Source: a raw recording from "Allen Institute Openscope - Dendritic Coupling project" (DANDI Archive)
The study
The authors image awake, head-fixed mice, free to run on a wheel, to ask whether coupling between apical dendrites and cell bodies of cortical pyramidal neurons depends on how well visual input matches predictions. Mice were habituated to Gabor-patch sequences and natural movies, whose patterns were violated in later sessions.

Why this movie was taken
It is one of many recordings, not chosen for what it shows, so it may be uneventful. Male mouse 661749 (Cux2-CreERT2;Camk2a-tTA;Ai93, 101 days old), posteromedial visual area; GCaMP6f in layer 2/3 pyramidal neurons (brighter when calcium rises with activity). Two planes, two-photon, simultaneous: left, nominal 55 µm, aimed at apical dendrites (may include upper somata); right, nominal 160 µm, aimed at cell bodies. Bright cells can ghost at the same spot in the other panel. Contrast is fixed but separate per panel, gamma 0.7. Motion-corrected and denoised by the authors; 3 raw frames (9.5 Hz) averaged per frame, about 0.3 s each; 0 to 50.12 s. Scale not recorded. Movies, with 1 s blanks between: 'Touch of Evil' forward then reversed 0.8-9.8 s; 'worms' reversed then forward 10.8-19.8 s; 'flower' reversed then forward 20.8-29.8 s; 'flower' forward then reversed 30.8-39.8 s; 'Touch of Evil' reversed 40.8-49.8 s. Running averaged 9 cm/s in the first 2.5 s, then 0.

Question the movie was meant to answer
Does fluorescence change in either plane, where and when, and is any change related between planes or to the movies, their reversals or running?

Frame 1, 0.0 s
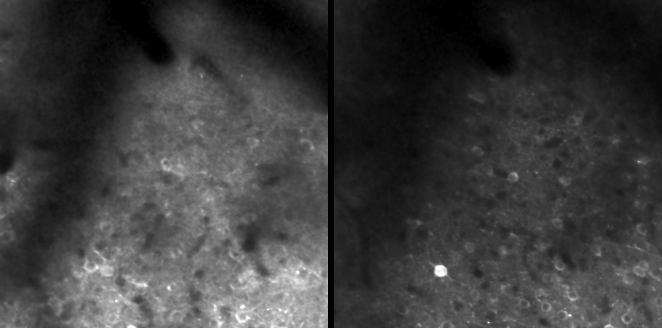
The tissue is layer 2/3 of a higher visual area, where pyramidal neurons send apical dendrites from their cell bodies up toward layer 1. Generally, feedforward visual input arrives mostly on basal and proximal dendrites, while feedback and contextual signals reach the apical tufts. Dendritic spikes and back-propagating action potentials can link the two compartments, and both let calcium in, which GCaMP6f reports with a decay of several hundred milliseconds. Forward and reversed movies will probe whether that link changes when a familiar sequence is violated.

The mouse is running just before the first movie, so locomotor arousal may already be raising cortical activity. In the shallow plane, dense neuropil and short dendrite segments surround several ring-shaped somata, so this plane also samples uppermost layer 2 cells. The deeper plane holds many dim rings, as expected when GCaMP stays out of the nucleus and calcium is low. One deep soma is intensely bright and filled, with thin processes; it could be firing strongly or have indicator in its nucleus, and one frame cannot decide. The filled patch at the matching shallow spot is probably its ghost. Large surface vessels absorb light and shadow both planes, and smaller dark spots are probably capillaries or unlabelled cells.

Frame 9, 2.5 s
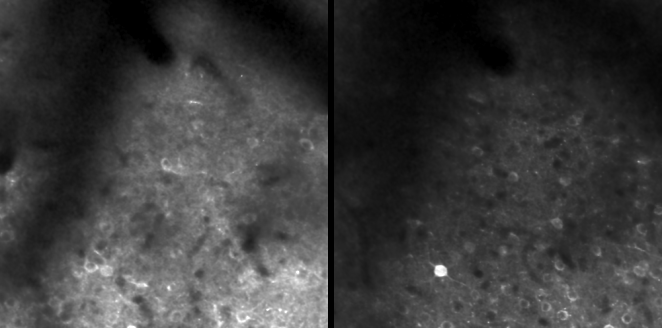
Single layer 2/3 neurons fire sparsely as 'Touch of Evil' begins, while most of the population stays near baseline. One deep pyramidal soma, dim before the movie, brightens at 1.3 s, peaks near 1.6 s and has largely faded by 2.2 s. That fast rise and decay suits a short spike burst opening voltage-gated calcium channels. It follows movie onset by about half a second, but the mouse is also running and one response cannot separate the two. A rounder soma, already active, is brightest around 0.9 s, then fades. A short deep process flashes near 0.9 s.

In the shallow plane, a beaded neurite near the lower edge of the tissue brightens from 0.9 s, peaks at 1.3–1.6 s and fades, and a separate dendrite segment lights up by 2.2 s and persists at 2.5 s. Neither has a matching deep flash, so neither is a ghost. Each could carry a local dendritic event or a back-propagating spike from a soma outside the deep plane. The intensely bright soma holds steady, favouring indicator-filled, possibly unhealthy cytoplasm and nucleus over bursting, although display saturation could hide fluctuations.

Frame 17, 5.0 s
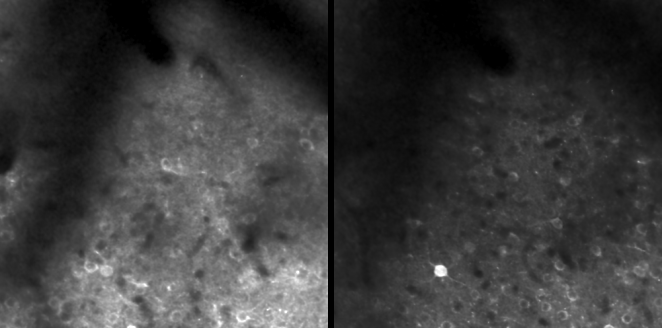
Activity stays sparse as the mouse stops running and the forward clip continues, with brief calcium events in single compartments rather than a population response. The shallow dendrite segment lit at 2.5 s is almost back to baseline by 2.8 s, which suits a short event followed by indicator decay rather than a sustained plateau. A deep soma at the edge of the field flares at 2.8 s and is dim again by 3.5 s, probably after a few spikes.

Near the vessel, a shallow punctum, perhaps a dendrite in cross-section, brightens to about 3.8–4.1 s, then fades. At 4.1 s the ring-shaped shallow cell brightens modestly where its soma meets the adjoining process. If that process is its dendrite, calcium rose in both, possibly through back-propagating spikes. Separate deep puncta flash at 3.8–4.7 s without an obvious shallow partner, so coupling between planes remains unshown. The shallow neuropil dims slightly by 5.0 s, compatible with falling locomotor arousal, but one stop cannot establish this.

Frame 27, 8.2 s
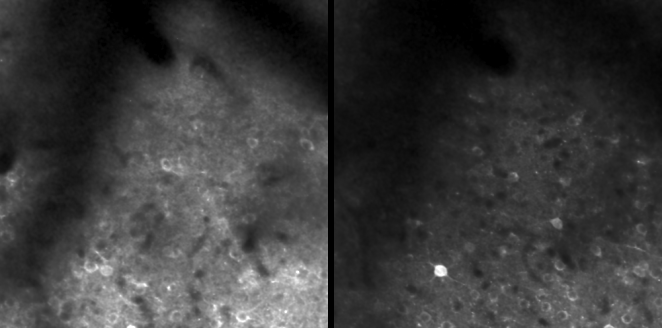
One deep pyramidal neuron, the same cell that fired at 1.6 s, fires what is probably a strong spike burst, while most of its neighbours stay near baseline. Its soma is a dim ring at 5.0 s, bright by 5.7 s and brightest at 6.0 s, when calcium also lights several proximal dendrites. Action potentials invading those dendrites and opening voltage-gated calcium channels would explain this. The dendrites fade before the soma, as expected where a high surface-to-volume ratio speeds calcium clearance. The soma falls through 7.3 s, rises again at 7.6 s, perhaps from a few more spikes, and at 8.2 s is still above its starting level. The matching shallow patch brightens and fades in step at the same spot, so it is most likely a ghost and not evidence of apical coupling.

Other cells follow, one after another. A small deep ring doubles its signal at 6.6–6.9 s. At 7.9 s the rounder deep soma active at 0.9 s brightens for about one frame, and a short shallow process beside the clustered somata brightens with it, too far to the side to be its ghost.

If the clip's halves are equal, reversal came near 5.3 s, just before the first burst. The mouse is still, so running does not explain it, but one pass cannot separate reversal from image content or spontaneous firing.

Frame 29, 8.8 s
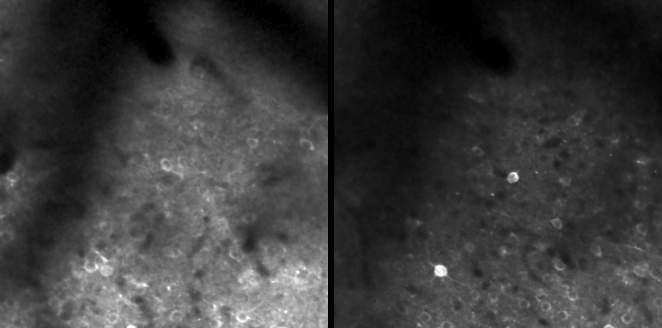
The rounder deep layer 2/3 neuron, already briefly active at 0.9 and 7.9 s, is probably firing a strong spike burst while most of its neighbours stay quiet. Its soma is a moderately bright ring at 8.2 s, brighter at 8.5 s and intense at 8.8 s, with short stubs of proximal dendrite just visible. GCaMP6f usually rises within about 0.1 s of a spike, so a climb across three frames suggests that spikes kept arriving and their calcium summed. Two other small deep profiles flash, one at 8.5 s and a punctum at 8.8 s; the punctum could be a neurite of this cell, but no visible process joins them.

The neuron that burst at 6.0 s, filled with signal at 8.2 s, has dimmed toward a ring, as expected when calcium is cleared after firing slows.

In the shallow plane, the short process beside the clustered somata brightens at 8.5 s and peaks at 8.8 s, in step with the rounder deep soma as at 7.9 s. It lies far to the side, so it is no ghost. Shared input to two cells is probably likelier than one long oblique dendrite, and no continuity is seen. The burst comes over 3 s after the presumed reversal, so image content or spontaneous firing fits better than an immediate reversal response.

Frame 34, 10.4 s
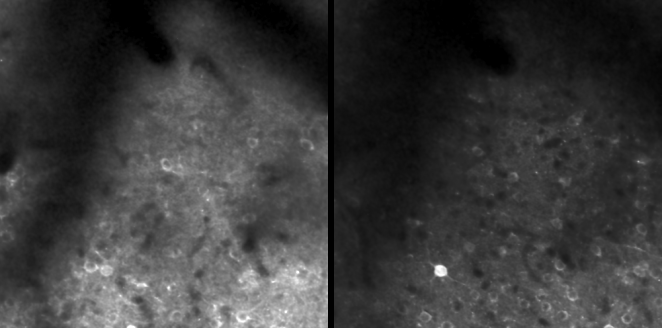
The rounder bursting neuron has stopped firing strongly and is clearing its calcium. Its deep soma falls steeply from 8.8 to 9.5 s, then more slowly to a dim ring by 10.4 s. Pumps and exchangers probably remove the calcium, with GCaMP6f's own unbinding adding to the lag. No further rise follows, so its two-step activity, a small event at 7.9 s and then the burst, ended near 8.8 s. The nearby punctum is almost gone by 9.1 s, well before the soma, which suits rapid clearance from a small neurite but does not show that it belongs to this cell. The neuron that burst at 6.0 s continues its slower decline.

In the shallow plane, the short process beside the clustered somata fades over the same frames, mostly by 9.5 s. Rising and falling together twice makes shared drive with the deep neuron plausible, though it proves no connection.

These declines begin before the clip ends at 9.8 s, so the blank did not cause them. No clear offset response follows by 10.4 s in either plane. The intensely bright soma remains steady.

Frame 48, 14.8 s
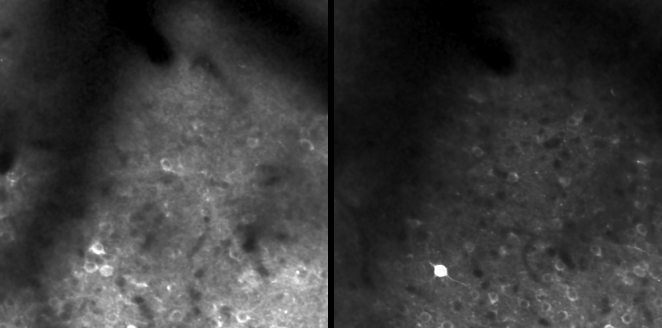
Layer 2/3 still works mainly through isolated single-cell bursts while the mouse sits still and reversed 'worms' plays. A deep pyramidal soma is already brightening at 10.4 s, close to full intensity by 10.7 s, brightest at 11.0 s, declining at 12.0 s and dim by 12.6 s. This is probably a strong burst. It begins before the movie starts at 10.8 s, so movie onset did not start it. The matching shallow spot brightens too, most likely as a ghost. Another deep soma climbs from 11.3 s to nearly three times its resting signal at 12.3 s, is half recovered by 13.2 s and also has a shallow ghost; that slow climb suggests a spike train.

An upper layer 2 soma above the paired cells, dim at 14.2 s, rises at 14.5 s and flares at 14.8 s. Nothing matches it in the deep plane, so its calcium rise is real. It precedes the presumed switch to forward play, near 15.3 s.

The intensely bright deep soma, its processes and its shallow ghost brighten in the same frame, 14.5 s. This weakens my earlier reading of a steady, indicator-filled cell: its calcium probably does rise with firing. Shared input to the two neurons is possible, but one coincidence is weak evidence.

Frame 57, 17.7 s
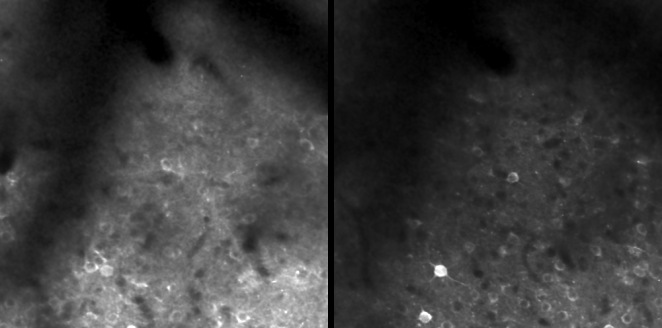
Deep layer 2/3 neurons fire a few staggered bursts in the presumed forward half of 'worms', while the upper layer 2 cell that flared at 14.8 s recovers. That shallow soma is already dimmer at 15.1 s and mostly back toward its resting level by 15.8 s, as expected after one brief burst.

In the deep plane, the neuron that burst at 11.0 s fires again: its soma rises slightly at 16.4 s, then steeply to 17.0 s, and is still bright at 17.7 s. This multi-frame climb suggests calcium summing over a spike train. The shallow patch above it follows as a ghost. A smaller deep soma brightens modestly at 17.0 s and fades by 17.7 s. The rounder neuron that burst at 8.8 s lights at 17.7 s, and the shallow process beside the clustered somata brightens in the same frame, their third shared rise. Different onsets among the deep cells argue against one synchronous response to the switch near 15.3 s; image content or spontaneous firing could drive each.

The intensely bright soma and its ghost have dimmed since 14.8 s, supporting genuine calcium fluctuation. The repeated pairing of the rounder deep soma with the shallow process is a relation between planes, but they lie far apart, so dendrite-to-soma coupling within one cell remains unshown.

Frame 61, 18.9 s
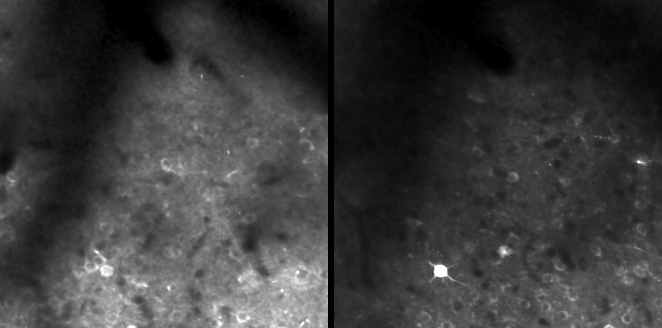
An upper layer 2 neuron and a deep neuron fire strong bursts together near the end of 'worms'. The rounder deep soma that lit at 17.7 s peaks at 18.0 s and is nearly at baseline by 18.6 s. In the shallow plane, a soma wedged between the paired cells and the short process beside them, hard to see until now, lights as a ring with an intense cap at 18.0–18.3 s and is fading by 18.6 s. Nothing at its place brightens in the deep plane, so it is a real cell, and its cap is what rose with the deep soma at 7.9 and 8.8 s. Two neurons at different depths therefore seem to share input, or to be linked by synapses; no process joins them. The soma that fired from 17.0 s also clears its calcium, and another small deep ring brightens for about one frame at 18.6 s.

By 18.9 s the intensely bright soma and its dendrites rise again, further evidence of real activity, and the upper end of the short shallow process brightens with them. A patchy deep profile, perhaps a soma grazed at its edge, a beaded deep neurite and another at the field's edge also brighten, as do a short shallow process farther off and some puncta. Shared input could recruit these compartments, but one near-coincidence could be chance. The mouse is still and the clip has not ended, so neither running nor movie offset explains it.

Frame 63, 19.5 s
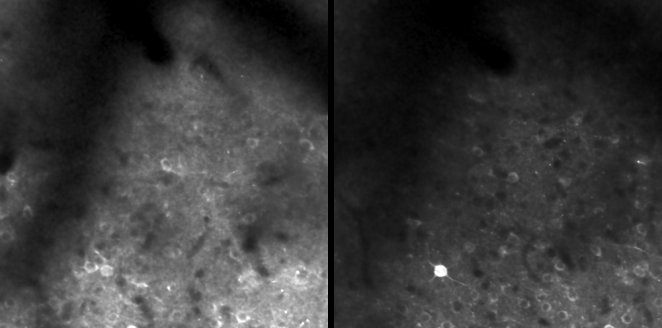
The near-coincident activity at 18.9 s proves brief, and the compartments involved now clear their calcium together. The patchy deep profile loses much of its signal by 19.2 s and is only a faint patch by 19.5 s, faster than the somatic decay after the 8.8 s burst. A short spike burst fits, but such quick clearance also suits a cluster of fine processes or a grazed cell edge.

The beaded neurite and the one at the field's edge fade over the same interval, as does the short shallow process, so none sustained a long plateau. The upper layer 2 soma that burst at 18.0–18.3 s keeps recovering too, more slowly. The intensely bright neuron's dendrites dim, and its soma begins to show internal texture as it comes out of display saturation. Its shallow ghost dims too.

A shallow ring across the large vessel rises from 18.9 s, peaks at 19.2 s at about one and a half times its resting signal and is slightly dimmer at 19.5 s. It has no deep match, so it probably fired a few spikes. The decay elsewhere begins before the clip ends at 19.8 s, so offset did not cause it.

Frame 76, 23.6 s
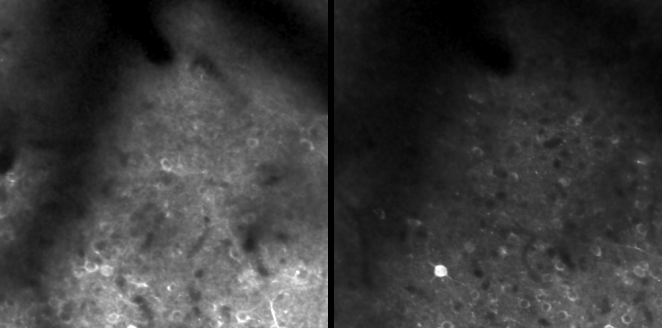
A shallow dendrite becomes active during presumed reversed 'flower', while most deep somata stay quiet. Near the lower edge of the imaged tissue, the trunk of this long process first lights weakly at 20.8–21.4 s, stays faintly lit through 23.0 s, then brightens strongly along its length and at a fork by 23.6 s. Calcium therefore rises across connected branches, which suits a back-propagating spike or a regenerative dendritic event better than input to one spine. No deep structure flashes at the matching spot, so it is not a ghost, but its parent soma is unidentified and coupling cannot be tested.

The intensely bright deep neuron rises again at 20.8–21.1 s, just as the clip starts, and fades by 22.1 s. At 21.4 s, a deep soma at the field's edge and a nearby punctum flare about 0.6 s after clip onset and are dim by 22.4 s. These few responses cannot establish visual drive, and both cells were already capable of firing at other times or stay silent at other onsets. The shallow ring across the vessel returns toward rest. The neuropil in both planes holds steady, so the summed background activity did not change with the clip.

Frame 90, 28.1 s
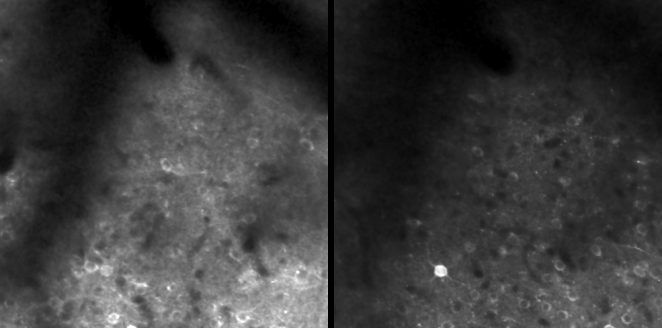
An upper layer 2 neuron fires what is probably a prolonged or repeated burst while most other cells stay quiet. Its shallow soma, near the lower edge of the imaged tissue, is a ring at 23.6 s, climbs steadily through 24.6 s, is intensely bright and filled from 24.9 s, is still so at 27.4 s, and is a moderate ring again by 28.1–28.4 s. A climb lasting over a second and then more than 2 s at high calcium outlasts the decay expected after one brief burst, so spikes probably kept arriving, although display saturation could hide separate peaks. The deep plane shows only a very faint copy at the matching spot, so the shallow signal is not a ghost. The cell is already intense before the presumed switch to forward 'flower' near 25.3 s, so the switch did not start it.

The branched shallow dendrite peaks at 24.0 s, is still lit at 24.3 s and is near baseline by 25.2 s, so its event was short and ended as the soma became intense. Deep activity is limited to a brief brightening of a small profile at 25.2 s and a punctum at 26.5 s, with no sign of coupling between planes.

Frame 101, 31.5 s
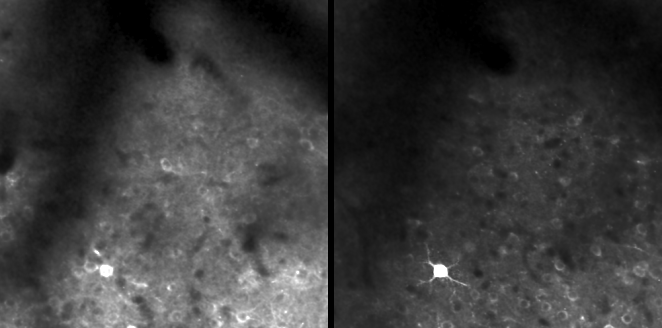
The intensely active deep pyramidal neuron fires what is probably its strongest burst so far, and this strengthens a candidate for coupling between planes. At 30.9 s its soma shows no rise; it jumps at 31.2 s, and by 31.5 s calcium fills the soma and several branching dendrites, as back-propagating spikes would do. The shallow soma-shaped patch is its ghost. The upper end of the short shallow process beside it also flares at 31.2 s and peaks at 31.5 s, as it brightened with this neuron at 18.9 s. It lies almost above an upward-running deep dendrite, so a ghost remains possible, but the bright lower dendrites leave no clear shallow copy. It may be this cell's ascending dendrite, although continuity is not visible. 'Flower' began at 30.8 s, a few tenths of a second before the rise, so a visual trigger is possible, though most other onsets brought no such burst; the mouse is still.

Earlier, two shallow processes and a non-matching deep one near the vessels flash at 28.7 s. The shallow soma across the vessel that fired at 19.2 s rises from 29.0 s, peaks near 29.6 s, before clip offset, and mostly clears by 30.9 s.

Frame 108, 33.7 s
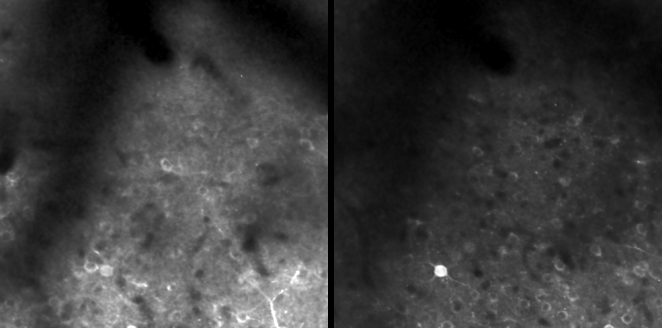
A shallow branched dendrite, the one active at 23.6–24.3 s, becomes active again while the intensely bright deep neuron recovers from its burst. Its lower trunk is only faintly lit from 31.8 to 32.8 s and clearly bright by 33.4 s; by 33.7 s calcium also fills the fork, two branches and a short stretch farther along the line of one of them. Involvement of connected branches again suits a back-propagating spike or regenerative dendritic event. The trunk leads by a frame, which fits spread from the soma side, but a stronger trunk signal could also cross threshold first. No deep structure matches it, so it is not a ghost, and its soma remains unidentified. The event precedes the presumed reversal near 35.3 s.

The deep neuron's dendrites have mostly faded by 31.8 s, whereas its soma and ghost decline more slowly. The short shallow process is still bright at 31.8 s, when the deep dendrite beneath it is faint. That weakens the ghost explanation and keeps it a coupling candidate, although its connection to the soma is still unseen.

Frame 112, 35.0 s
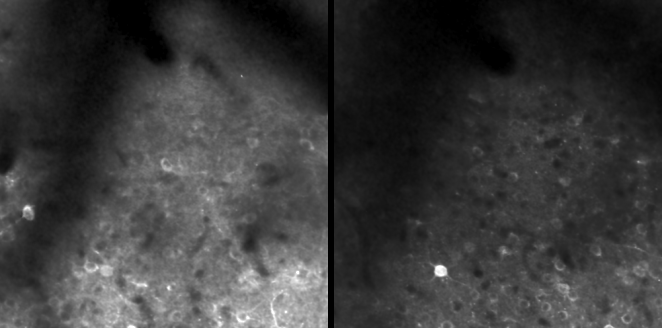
The upper layer 2 neuron across the large vessel begins what is probably a spike burst while the branched shallow dendrite recovers. Its soma is barely visible through 34.4 s, a faint ring at 34.7 s and bright at 35.0 s, when a thin process beside it also lights. The rise over two frames suggests calcium summing over several spikes, some of which may have invaded that process. The matching deep spot stays dark, so this is not a ghost. It is the cell that fired at 19.2 and 29.6 s, so it fires repeatedly at irregular intervals. The rise precedes the presumed reversal near 35.3 s, so reversal did not start it.

In the dendrite, the thinner branch and the outlying stretch are lit at 34.0 s and nearly gone by 34.4 s, while the fork fades more gradually and the curved branch and trunk are still lit at 35.0 s. Faster clearance in the thinnest branches would explain this, though stronger signals could also simply outlast weaker ones.

Two small deep profiles brighten modestly at 35.0 s, without a visible link to either shallow event.

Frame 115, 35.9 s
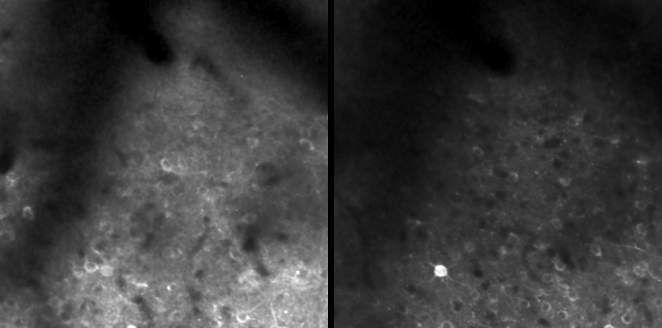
The upper layer 2 neuron across the vessel has stopped firing strongly and is clearing its calcium, so its strongest firing was short. Its soma is brightest at 35.0 s, almost as bright at 35.3 s, a moderate ring at 35.6 s and a dim but still clear ring, well above rest, by 35.9 s. The thin process beside it fades ahead of the soma, as expected if the two are connected and a small neurite clears calcium faster.

The trunk of the branched shallow dendrite also loses most of its signal, ending that event. In the deep plane, one of the two small profiles from 35.0 s is already fading at 35.3 s, while the other peaks then and dims by 35.6 s. Neither lies beneath the recovering soma or dendrite.

The presumed reversal near 35.3 s therefore falls amid mostly declining activity, with no clear new response in either plane by 35.9 s. The intensely bright deep neuron changes little.

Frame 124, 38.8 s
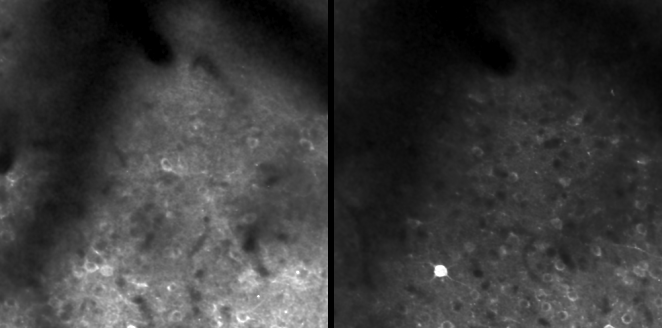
The upper layer 2 neuron across the vessel probably fires a few more spikes before finally recovering. Its soma is still a clear ring at 35.9 s and slightly brighter at 36.6 s, then dims through 36.9 and 37.2 s and is almost undetectable by 37.8 s. A small second rise on a falling signal suits a few late spikes after the main burst. The trunk of the branched shallow dendrite finishes clearing its calcium over the same period.

Activity then shrinks to small compartments. One shallow punctum flashes at 37.8 s and is nearly gone by 38.5 s, when another lights lower in the tissue and lasts to 38.8 s. These may be spines, boutons or dendrites in cross-section. A short deep neurite flashes at 38.8 s with no shallow partner, and the intensely bright deep soma rises in the same frame, probably from renewed firing. Coupling remains unshown, and these staggered events, during presumed reversed 'flower', give no common reversal response.

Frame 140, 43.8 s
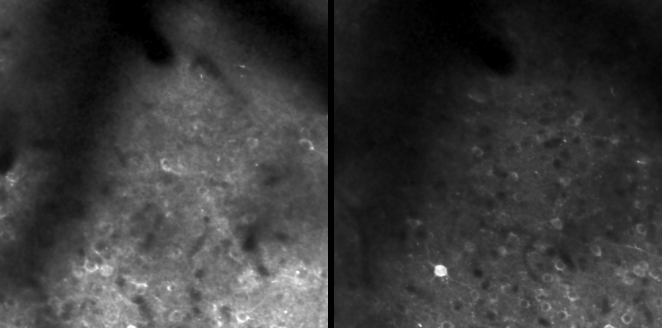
The deep pyramidal neuron that burst at 6.0 s fires what is probably a brief burst between clips, while most of layer 2/3 stays quiet. Silent through 'worms' and nearly all of 'flower', its soma is dim at 39.7 s, bright at 40.3 s and close to rest by 41.3 s, with a small further rise at 41.6 s. The first rise falls in the blank after 'flower' ends, so an offset response is possible, but spontaneous firing fits equally well. Only the faint ghost above it brightens. A deep profile at the field's edge brightens separately by 39.7 s, before clip offset, and is dim by 40.3 s.

No shared response follows the start of reversed 'Touch of Evil' at 40.8 s, although a small deep ring, the one that lit at 18.6 s, brightens again near 41.9 s. By 42.2–43.8 s small shallow processes near the upper vessel brighten, and a ring cell at the shallow field's edge and its adjoining process are slightly brighter at 43.8 s; back-propagating spikes could link those two. The short deep neurite from 38.8 s flashes again at 42.9 s. The intensely bright soma gradually dims and regains internal texture, suggesting slower firing and calcium clearance.

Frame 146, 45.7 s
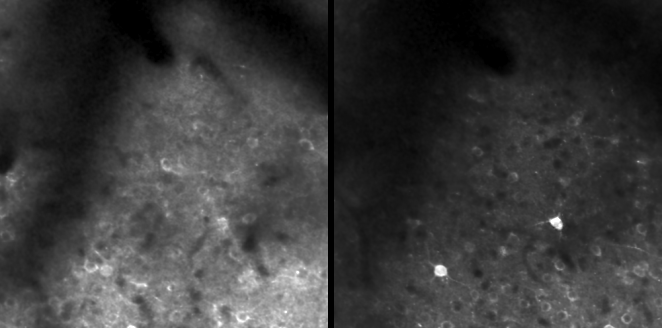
The deep pyramidal neuron that burst at 6.0 s abruptly fires another strong burst, this time about 5 s into reversed 'Touch of Evil', while its neighbours stay near baseline. Its soma is dim through 45.4 s, then intense at 45.7 s, and calcium also fills a proximal dendrite to one side, as back-propagating spikes would do. A jump within one averaged frame suggests closely spaced spikes. The shallow spot directly above brightens at the same time and is most likely its ghost, so it says nothing about apical coupling.

The timing is telling. The earlier burst also jumped at 5.7 s, 4.9 s into a 'Touch of Evil' clip that had presumably just reversed; if so, the same images were playing. Image content is therefore a better explanation than before, and a response to the reversal itself a weaker one, since this clip ran in reverse from its start. The same cell also fired in the blank at 40.3 s, so chance cannot be excluded. The mouse is still.

Before this, a deep punctum flashes at 44.1 s. A separate deep neurite and a shallow process near the upper vessel both peak around 44.4–44.8 s, then fade. They are offset laterally, so neither is the other's ghost, but shared timing alone does not link them. The edge ring cell and its process dim together.

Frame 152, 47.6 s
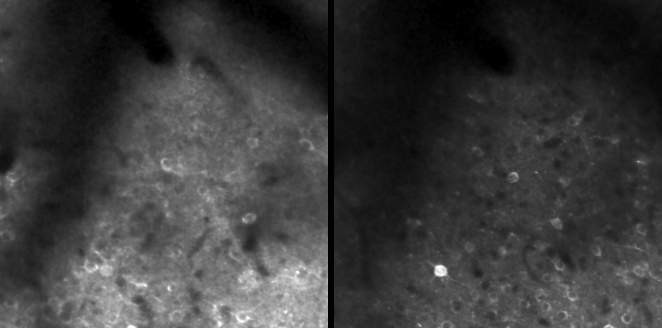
Several layer 2/3 neurons now fire in the order and at the times in which they fired during the earlier reversed half of 'Touch of Evil', which suggests that the images drive them. The deep neuron that burst at 45.7 s clears its calcium: its soma and side dendrite are still intense at 46.0 s, the dendrite is almost gone by 46.3 s, and the soma falls to a moderate profile by 47.6 s. The shallow patch above fades in step, supporting a ghost. A small deep ring lights at 46.7–47.0 s, as it did at 6.6–6.9 s. The rounder deep soma brightens at 47.6 s, with the upper layer 2 soma that pairs with it rising weakly in the same frame, as both did at 7.6–7.9 s. All three steps recur about 40 s after their first appearance. In primary visual cortex, neurons answer a repeated movie with sparse, precisely timed spiking episodes (PMC8397750), and this would look the same.

Not everything repeats. An upper layer 2 soma beside a dark vessel, a faint ring through 46.7 s, brightens at 47.0 s, peaks near 47.3 s and is still bright at 47.6 s without having fired earlier. The deep plane shows no match, so its calcium rise is real.

The rounder deep soma and its shallow partner are too far apart to be soma and dendrite with any confidence, so coupling within one cell remains unshown.

